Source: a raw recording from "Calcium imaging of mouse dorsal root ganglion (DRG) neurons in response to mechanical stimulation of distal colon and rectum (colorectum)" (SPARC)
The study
The authors apply mechanical and chemical stimuli to the mouse colorectum, still attached to its DRGs ex vivo, and image the ganglia to characterise colorectal sensory neurons and map where they lie. The collection covers many mice, spinal levels and stimuli; this is one recording of many, not chosen for what it shows.

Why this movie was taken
It is one of the mechanical tests on the T13 ganglion of a female mouse (15.5 weeks, saline group). From the file name, the stimulus is probably graded colorectal distension (steps from 15 to 60 mmHg); onset times are not recorded. VGLUT2 sensory neurons express GCaMP6f (brighter when calcium rises); only a small share of a ganglion's neurons serve the colon. Widefield. Top: fluorescence as deposited, reduced in size. Bottom: same field, aligned, showing each spot's rise over its baseline relative to its surroundings (black none, white 4%), lightly smoothed; it hides whole-field changes, and focus shifts, movement or debris can light it up. Rings or crescents appearing there during tissue shifts are probably dust on the optics. 175 frames, about 35 s (timed from this mouse's other recordings), one frame kept in 12, so brief events can be missed. Scale not recorded.

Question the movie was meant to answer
Does any neuron in this ganglion change its calcium signal during the recording, and if so, where and when?

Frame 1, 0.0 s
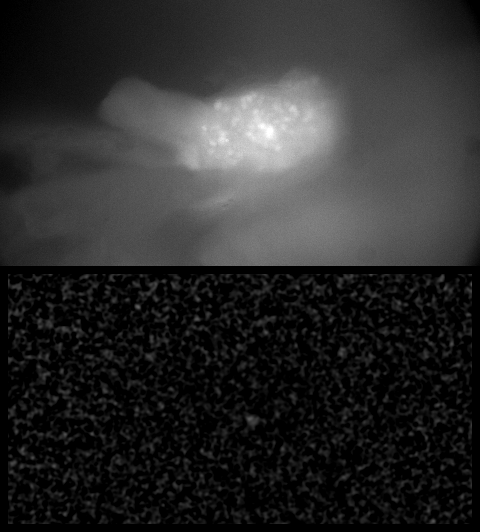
The T13 ganglion holds the cell bodies of sensory neurons whose axons run out to body wall and viscera and centrally to the spinal cord; a small share reach the colorectum. When distension stretches the gut wall, mechanosensitive endings there depolarise and fire. Spikes travelling toward the cord also invade the soma along its stem axon, opening voltage-gated calcium channels, so GCaMP6f in VGLUT2 neurons should brighten in whichever cells serve the stretched gut. Calcium then falls over seconds as pumps and buffers clear it. The test, probably graded distension, asks which neurons are recruited and where they sit.

Now the ganglion appears largely quiet. Dozens of somata stand out as bright spots packed in its body, while the paler trunk leaving one end is probably nerve or root, where axons replace cell bodies. Resting brightness mixes reporter expression, resting calcium and depth, so the brightest central cluster is not necessarily active. Relative to baseline, nearly everything is noise; one faint, roughly soma-sized patch near the ganglion's lower margin, below that cluster, is slightly raised. It could be a neuron with modestly elevated or declining calcium, or a slight focus difference; one frame cannot decide.

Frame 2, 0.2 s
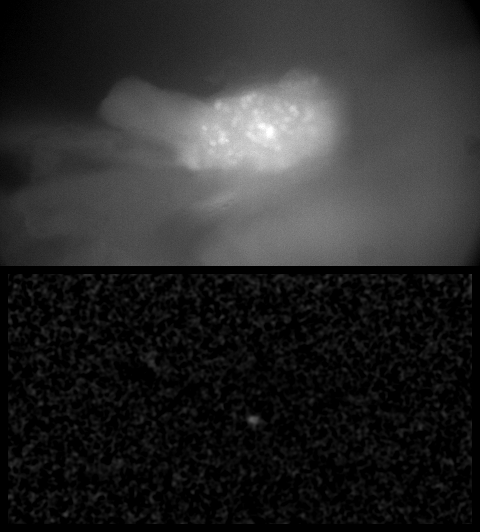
One neuron near the ganglion's lower margin is probably holding a small calcium elevation, while the rest of the population stays at baseline. The faint patch noted at the start is still in the same place, now more compact and slightly clearer against a quieter background. Random noise would be unlikely to recur there at soma size, so this weakens the noise explanation. The soma stands only one to two percent above its surroundings, and the change since the start is too small to call a new rise.

A lasting signal fits GCaMP6f in a soma, where calcium typically outlives a spike burst by hundreds of milliseconds or more. The cell could be firing spontaneously or still clearing calcium from activity before the recording; nothing ties it to distension. A focus effect is unlikely, because the other somata are no sharper or softer than before. The weak brightening along the trunk's upper edge, beside a darker patch, probably reflects slight movement rather than axonal calcium.

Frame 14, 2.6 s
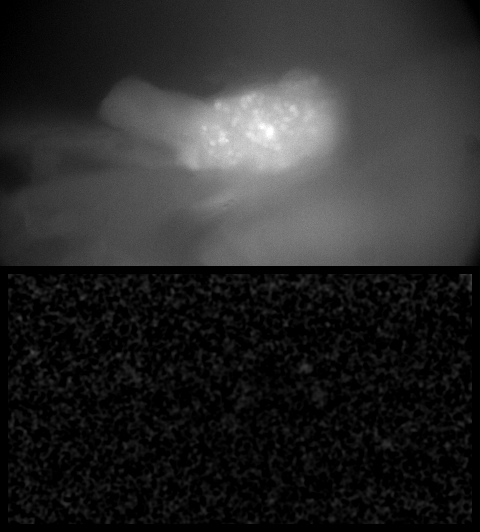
The neuron near the ganglion's lower margin has returned to baseline, so it was probably clearing calcium after one or a few spikes rather than holding a raised level, as I suggested earlier. Its signal is already weaker by 0.6 s, barely a trace at 1.0 s and lost in the noise from 1.4 s on. A fall within about a second suits GCaMP6f releasing calcium as pumps, exchangers and mitochondria remove it from the soma. It also suggests that firing did not continue, since repeated spikes would have kept refilling the cell.

A focus shift is now less likely, because neighbouring somata did not fade with it. Without a known onset, the cell could have fired spontaneously or to a stimulus.

A second soma, in the upper part of the ganglion toward the end away from the trunk, may be starting to load calcium: a compact spot stands out there at 2.6 s, after fainter hints from about 1.6 s. Its rise is under one percent, so it is still close to noise. The trunk's diffuse brightening comes and goes, probably with movement.

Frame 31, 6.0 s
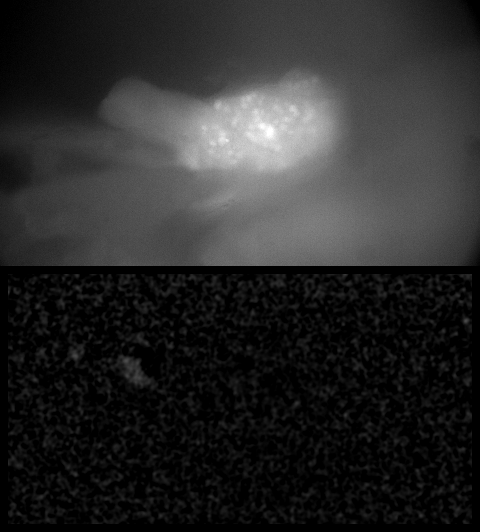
The lower-margin neuron has probably fired again, and the population otherwise shows no sustained recruitment that would suit a continuing distension. Its soma is at baseline at 4.8 s, jumps to nearly 2% above its surroundings at 5.0 s, and fades to baseline by 6.0 s. It lies in exactly the place that faded earlier, so this is the same cell. A rise within 0.2 s and a slower fall is the shape expected when spikes let calcium in and pumps then remove it; tissue movement or noise would not favour that shape. In intact mouse DRG GCaMP6f follows single spikes up to about 4 Hz (PMC6513768), so one or a few spikes could suffice. The upper soma noted at 2.6 s peaks at 2.8 s and is lost by about 3.4 s, a weaker case for firing.

The larger brightening at 6.0 s lies on the trunk near its free end. It is broader than a soma and borders a darkened strip, so the nerve has probably shifted or flexed slightly; a volley in its axons is less likely. A tug from the gut is possible, but nothing shows it. The small spot beyond the trunk, faint from about 2.6 s, creeps toward it, as drifting debris would and a fixed neuron would not.

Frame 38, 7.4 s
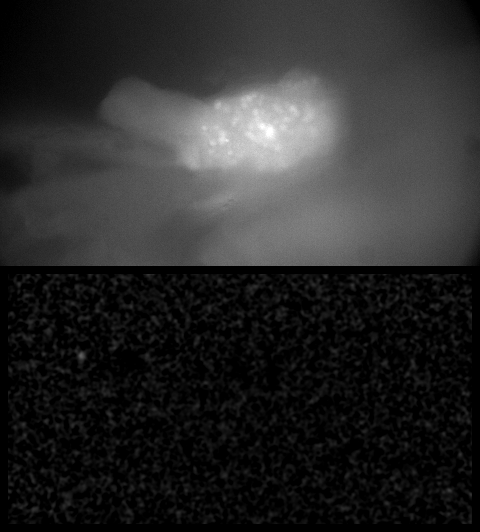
The ganglion's neurons stay at baseline: no soma shows a rise that stands out from the noise, and the lower-margin neuron does not flash again. Its pulse at 5.0 s was therefore brief and not the start of a continuous discharge. If the gut is being stretched now, the imaged VGLUT2 cells are not responding with a detectable somatic calcium rise. Sparse spikes, or cells too deep to resolve, could still be missed.

The trunk's brightening holds at 6.2 s, then vanishes by 6.4 s together with the dark strip beside it. Bright and dark sides disappearing together fits a nerve flexing and settling back. A volley in its axons would not explain the dark side, and no soma brightened with it, although not every axon there need belong to an imaged cell.

The small spot beyond the trunk persists, but it shifts toward the trunk mainly between 6.4 and 6.8 s and is otherwise nearly still, so its creep is unsteady. It lies outside the ganglion, so it is still probably debris.

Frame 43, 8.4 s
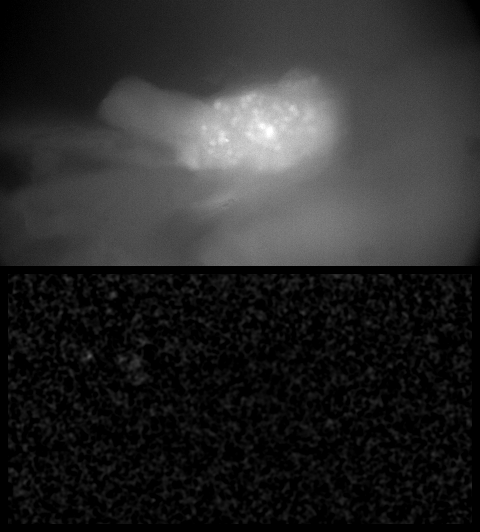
The ganglion's neurons remain at baseline: no soma rises above the noise, and the lower-margin neuron stays silent. Having pulsed at the start and again at 5.0 s, it is not firing regularly enough to follow a held stretch, so the imaged population gives no sign of a distension response so far. A neuron firing a few isolated spikes between the kept frames could be missed.

The only change is in the trunk, which is probably flexing again near its free end. A patch there is darker than baseline at 7.4 s, gains a weak bright flank on its ganglion side by 8.0 s, and is replaced by diffuse brightening at 8.4 s. One stretch of nerve turning from dark to bright suits tissue tilting or shifting in depth better than axonal calcium, which would not explain the dark phase or its bright flank. What moves the trunk, whether bath flow or a pull from the gut, cannot be told.

The spot beyond the trunk edges closer to it again and fades slightly, still consistent with debris.

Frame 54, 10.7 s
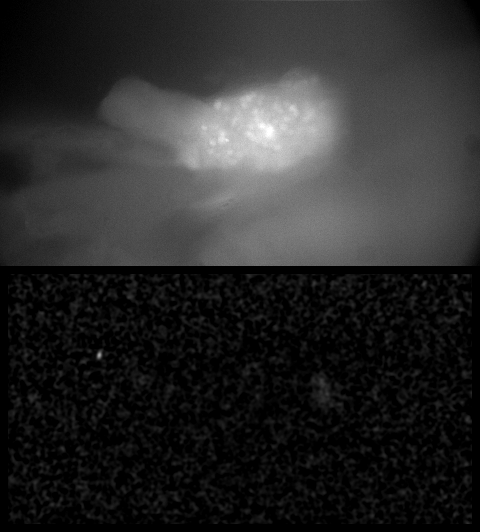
One or more neurons at the ganglion's far end, opposite the trunk, may be starting to raise their calcium. A diffuse patch is barely visible there at 9.7 s, persists through each later frame and is clearest at 10.7 s. A single spike burst should brighten a GCaMP6f soma quickly and then decay, so a gradual climb over about a second would need continued firing, as a maintained stretch of the gut could drive. The patch is several somata wide and has no cell-like outline. That could be light scattered from deep neurons, but that end of the ganglion lifting or tilting slightly is at least as likely. A separate soma above the central cluster may have fired briefly: a weak, compact spot is visible there from 8.7 to 9.3 s. The lower-margin neuron stays silent.

The trunk's brightening peaks at 8.7 s with a dark strip beside it, fades by 9.3 s and returns weakly at 10.3 s, probably more flexing. The spot beyond it regains brightness while still creeping toward the trunk, which fits debris and not a fixed cell.

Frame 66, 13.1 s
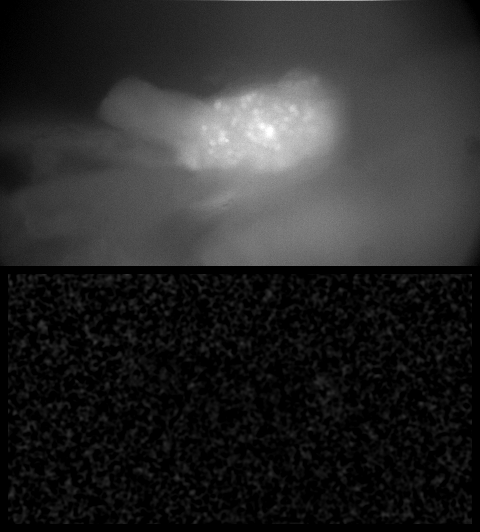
The possible activity at the ganglion's far end is subsiding without spreading to more neurons. The diffuse patch holds at about the same strength to 11.5 s, weakens from 11.9 s and is only a trace by 13.1 s. If neurons produced it, firing probably slowed or stopped and pumps and exchangers then cleared the calcium, leaving GCaMP6f to dim over one to two seconds. This weakens my suggestion of a continuing climb: a maintained stretch could still give such a course if the afferents adapted, but no stimulus timing supports that. The patch never sharpens into a soma, so that end of the ganglion tilting and settling back remains at least as likely.

The other somata, including the lower-margin candidate, show no clear rise. The spot beyond the trunk creeps on, dims by 12.3 s and is gone at 12.7 s, as debris drifting out of focus would.

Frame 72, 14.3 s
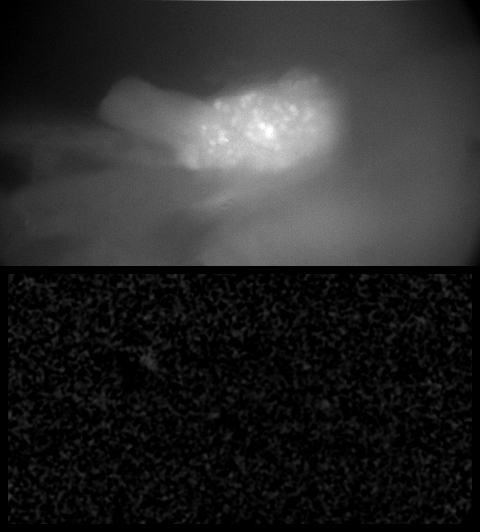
The ganglion's neurons are mostly at rest, and nothing suggests that distension is recruiting more of them. At the far end, the earlier activity has not quite cleared. A weak trace lingers through 13.9 s, and by 14.3 s only a small, roughly soma-sized spot remains on its lower side. This could be one neuron still extruding calcium, but the spot is barely above noise and lies a little below the centre of the earlier patch. Slight tissue tilt or focus drift explains that shift better than a fixed cell dimming in place. The lower-margin candidate stays silent.

The trunk is probably flexing again. Its middle stretch darkens slightly from about 13.9 s, and at 14.3 s a brighter patch appears on the ganglion side of a dark area. This pairing repeats the earlier bouts, which strengthens the movement reading over an axonal volley. The spot beyond the trunk does not return.

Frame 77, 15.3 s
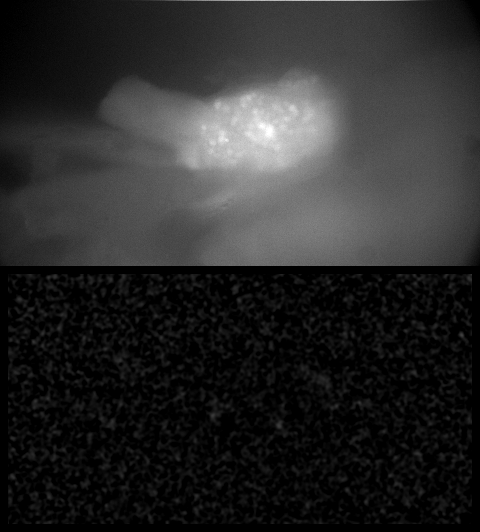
A soma near the ganglion's lower margin may be raising its calcium, but it is a different cell from the one that pulsed at the start and at 5.0 s. A compact signal appears at 14.7 s and stays in place through 15.3 s; it lies about three soma widths farther from the trunk than the earlier cell, which remains at baseline. Lasting at least 0.6 s and never exceeding about one percent, it could be a few spikes loading a soma faster than pumps clear it, yet it is barely above noise. A connection to distension cannot be tested.

The far-end patch also returns, but it broadens and shifts upward from the small spot seen at 14.3 s. A fixed neuron would not travel, so slight tilting fits better. A weak patch near the trunk-side cluster is clearest at 15.1 s and is fading by 15.3 s. Several sites changing together could mean shared afferent input, but a small tissue movement is at least as likely and could also add to the lower-margin signal. The trunk's bright and dark pairing weakens by about 14.9 s, as a nerve settling back would.

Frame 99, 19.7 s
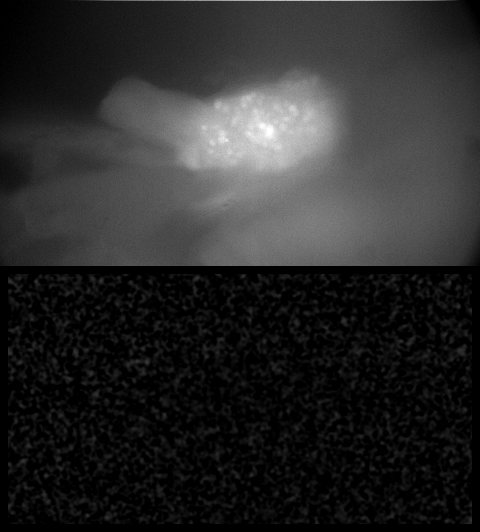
The ganglion's neurons are back at baseline, so the weak calcium rise in the second lower-margin soma, if it was one, was brief. Its compact signal, present at 15.3 s, is lost in the noise by 16.1 s and does not return. That fits pumps and exchangers clearing a small load after a few spikes, with no continued firing to refill the soma. The far-end patch fades over the same period, however, so a small tissue movement affecting both sites is still possible. No new soma stands out, which argues against sustained recruitment by a maintained stretch, although sparse spikes could be missed.

The trunk keeps flexing. It brightens beside a dark strip at 15.5 to 15.7 s, reverses at 16.3 s to a dark area with a bright flank on the ganglion side, and brightens beside a dark strip again at about 18.5 to 18.7 s. Brightness passing back and forth between two neighbouring stretches is what a rocking nerve would produce; an axonal volley would brighten the trunk without darkening its neighbour. The somata stay quiet throughout, which also fits movement.

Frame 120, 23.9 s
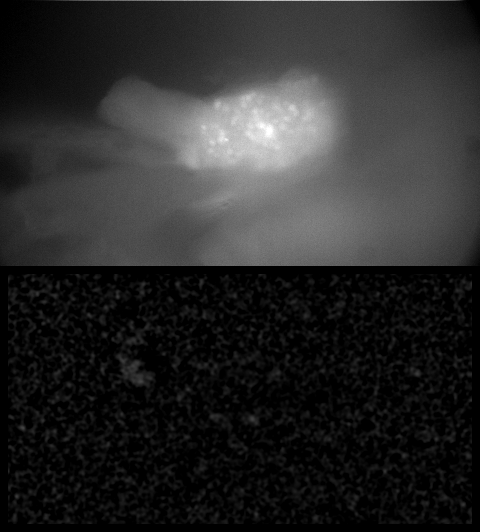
Three or four neurons may be producing small, brief calcium rises, but there is still no sustained recruitment. The clearest lies above the central cluster, where the compact spot seen around 9 s returns: it brightens from 22.3 s and fades over more than a second, as calcium clearance after a few spikes could produce. Near the lower margin, a weak signal below the trunk-side cluster is present from about 21 s to 22.5 s and only faintly afterwards. Another lies below the central cluster at 22.5 to 23.5 s, but at 23.9 s a sharper spot appears one to two soma widths nearer the trunk. A fixed neuron cannot move, so these are two cells. The new spot sits exactly where the first neuron pulsed at 0.0 and 5.0 s, and it switches on within about 0.2 s, so that cell has probably fired again. Several of the weaker sites rise together at 22.5 s, which could mean shared input, but slight movement is at least as likely.

The trunk brightens at 21.1 s, darkens by 21.9 s, and brightens again at 23.9 s beside a darkened area. That reversal strengthens the flexing explanation over an axonal volley.

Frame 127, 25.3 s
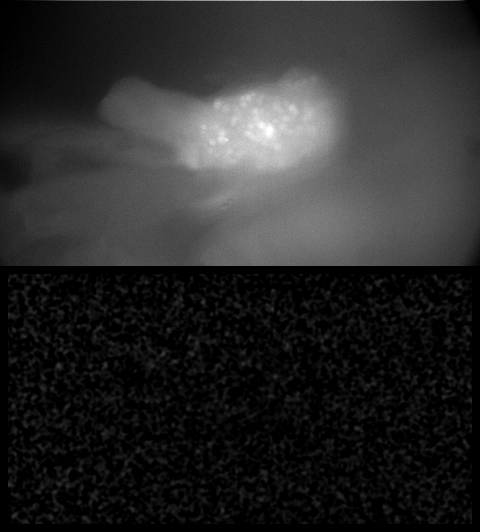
The first lower-margin neuron completes another brief calcium pulse, and the ganglion's other neurons settle to baseline. Its spot holds in place at 24.1 s, weakens at 24.3 s and is lost by 24.5 s, so about one percent of extra fluorescence clears in well under a second. A soma that brightens for the third time in the same place, with little signal between, is more simply explained by a few spikes and rapid calcium removal than by tissue settling. The fainter signal below the trunk-side cluster and the trunk's brightening with its dark partner disappear over the same few tenths of a second, which could suggest one small movement. The trunk flexes often, however, and this cell's earlier pulses did not keep time with it, so the overlap is probably chance.

From 24.5 to 25.3 s no soma rises above the noise. If the gut is being stretched now, it drives no detectable response in the imaged VGLUT2 cells, though isolated spikes could be missed.

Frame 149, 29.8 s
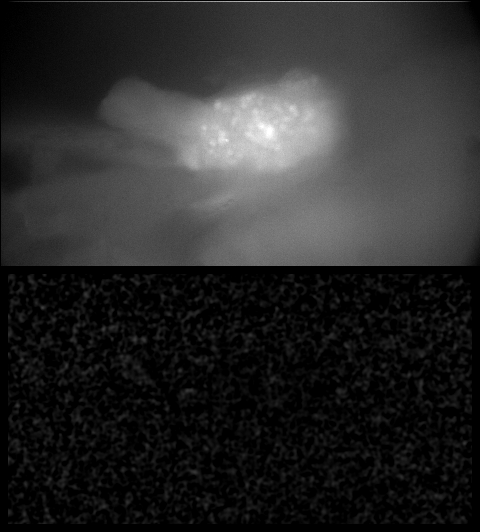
The ganglion's neurons stay at baseline, with no soma giving a calcium rise that clearly stands out from noise. If distension is under way, it still recruits no imaged VGLUT2 cell detectably, and the lower-margin neuron remains quiet. A weak compact spot on the ganglion's upper margin comes and goes at about 25.6 and 29.2 s. It could be a cell firing a few spikes, but it lies at the tissue edge, where small shifts would also brighten it. Isolated spikes, or transients between the sampled moments, could be missed.

The trunk is probably flexing again. Its stretch toward the free end brightens at 26.1 s, weakens at 26.8 s, and brightens again at 27.6 s beside a darkened area on its ganglion side. Both are gone by 28.4 s, and a faint streak with a dark edge returns at 29.8 s. Axonal calcium could explain the bright part but not the dark partner, so these bouts further favour movement over a volley.

A faint spot near the trunk–ganglion junction appears at 29.8 s, with the trunk's change. It could be a cell beginning to respond, but slight movement or noise is more likely.

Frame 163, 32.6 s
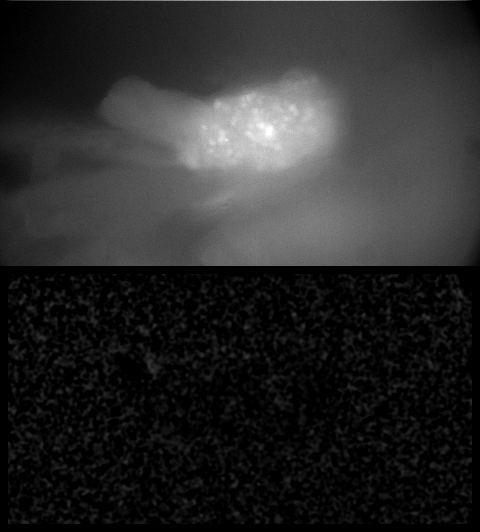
Most of the ganglion's neurons stay at baseline, so there is still no recruitment of the kind a maintained stretch should produce. The first lower-margin neuron has probably fired a few spikes once more: its compact spot brightens about one percent from 30.2 s and is gone by about 31 s. It is the fourth pulse in exactly the same place. The intervals between pulses, about 5, 19 and 6 s, are irregular and each pulse lasts about a second or less. Low-threshold colorectal afferents studied in mouse lumbosacral ganglia respond at every step of a distension series held 5 s per pressure (PMC6513768), so this pattern looks more like sparse background firing than a stepwise stretch response. The spot near the trunk–ganglion junction recurs only as faint traces at 30.8 and 31.6 s, never building as a sustained response would.

The trunk is probably flexing again. It brightens weakly at 30.8 s, is quiet at 31.2 s, then brightens at 32.2 s beside a dark area. By 32.6 s that dark area is larger and the bright flank lies slightly closer to the ganglion. A bright edge displaced alongside a growing dark partner fits nerve movement better than an axonal volley, and no soma brightens with it.

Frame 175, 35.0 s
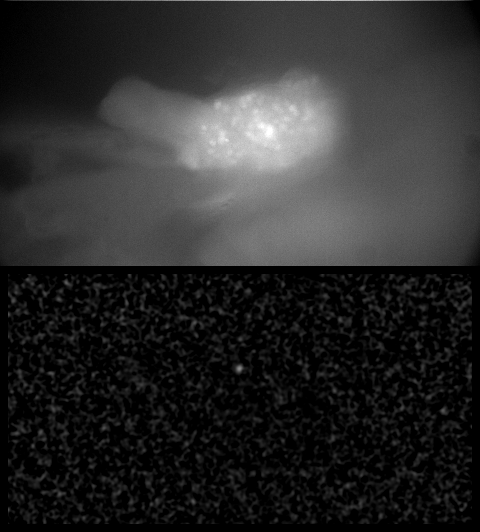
One neuron in the ganglion's upper part, between the trunk-side and central clusters, has just raised its calcium. Its soma is at baseline at 34.6 s, about 3% above its surroundings at 34.8 s and still there, unmoved, at 35.0 s. Spikes invading a soma open calcium channels within milliseconds, and GCaMP6f brightens over tens to hundreds of milliseconds, so a rise this abrupt fits a short burst. The rise is roughly ten times the noise and lasts two frames in one place, which makes a noise peak or drifting debris unlikely. In other recordings of this ganglion, one with shear stimulation and another distension test, the same site brightens as abruptly and decays over about a second, as a spiking neuron would. Here the recording ends before any decay can be followed. The trunk's bright and dark pairing, present from 33.8 to 34.6 s, fades by the end, and no other soma brightens, so broad tissue movement does not explain it.

A faint, irregular patch by the central cluster persists from 33.0 to 34.6 s, then is lost; weak firing or slight movement could explain it. The recording ends without sustained recruitment, and without stimulus timing the late cell cannot be called colorectal.

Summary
Sensory neurons in the T13 ganglion send axons to body wall and viscera. Stretch-sensitive endings fire when the gut distends; spikes that invade the soma admit calcium, brightening GCaMP6f until pumps and exchangers clear it. Here most VGLUT2 somata stayed near baseline for 35 s, and no group was recruited and held active. One neuron near the ganglion's lower margin, below the central cluster, gave four brief pulses in exactly the same place: one already under way at 0.0 s and gone by about 1.4 s, then others starting at 5.0, 23.9 and 30.2 s. Each reached 1–2%, and the clearest rose within 0.2 s and fell over less than a second. Weaker spots elsewhere, at about 2.8 s in the upper far part, 9 and 22.5 s above the central cluster, and 15 and 23 s along the lower margin, are near noise. The far end brightened diffusely at about 9.5–13 s without outlining a cell, so tilting is at least as likely as firing. The trunk rocked throughout, one stretch brightening as its neighbour darkened, which fits movement and not axonal calcium. At 34.8 s one upper neuron brightened abruptly by about 3% and was still bright at the end.

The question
Yes: two neurons very probably changed their calcium signal. The first lies at the lower margin below the central cluster and pulsed at 0.0, 5.0, 23.9 and 30.2 s. Its pulses did not keep time with the trunk's movement or with focus. The second lies in the upper ganglion, between the trunk-side and central clusters, and brightened between 34.6 and 34.8 s; its decay was not recorded. Both sites also give calcium-like transients in other recordings of this ganglion, which supports their being neurons. Several other somata may have risen weakly. No sustained response was detected, although a soma in another distension recording of this ganglion holds a rise of several percent for seconds. Without stimulus times neither neuron can be linked to distension, and brief transients could have been missed.

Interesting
1. The lower-margin neuron fires sparsely here but far more often, and up to about 4%, in a recording of the same ganglion with fluid flow along the colorectal lining. It could be a mucosal afferent, a class that answers shear but not distension in lumbosacral ganglia (PMC6513768), or a spontaneously active cell whose rate drifts. Confidence is high that it fires, low on its class. Logged stimulus onsets, repeated shear and distension trials, and severing the gut nerve would separate these.

2. The late upper neuron also fires in shear and other distension recordings. It could be a high-threshold afferent recruited late in a pressure series, or an unrelated spontaneous cell. Confidence is high that it is a calcium rise, low that it is distension-related. The skipped frames, a longer recording with logged pressure, and retrograde labelling from the colorectum would help.

3. The trunk rocks every few seconds, and does so in the shear recording too, so the motion does not need distension. Bath flow is one source; gut contractions are another, though in an earlier lumbosacral version of this kind of preparation the bath already contained nifedipine (PMC6513768), which relaxes gut muscle. Confidence is high for movement, low for its source. Stopping perfusion and filming the gut simultaneously would test this.

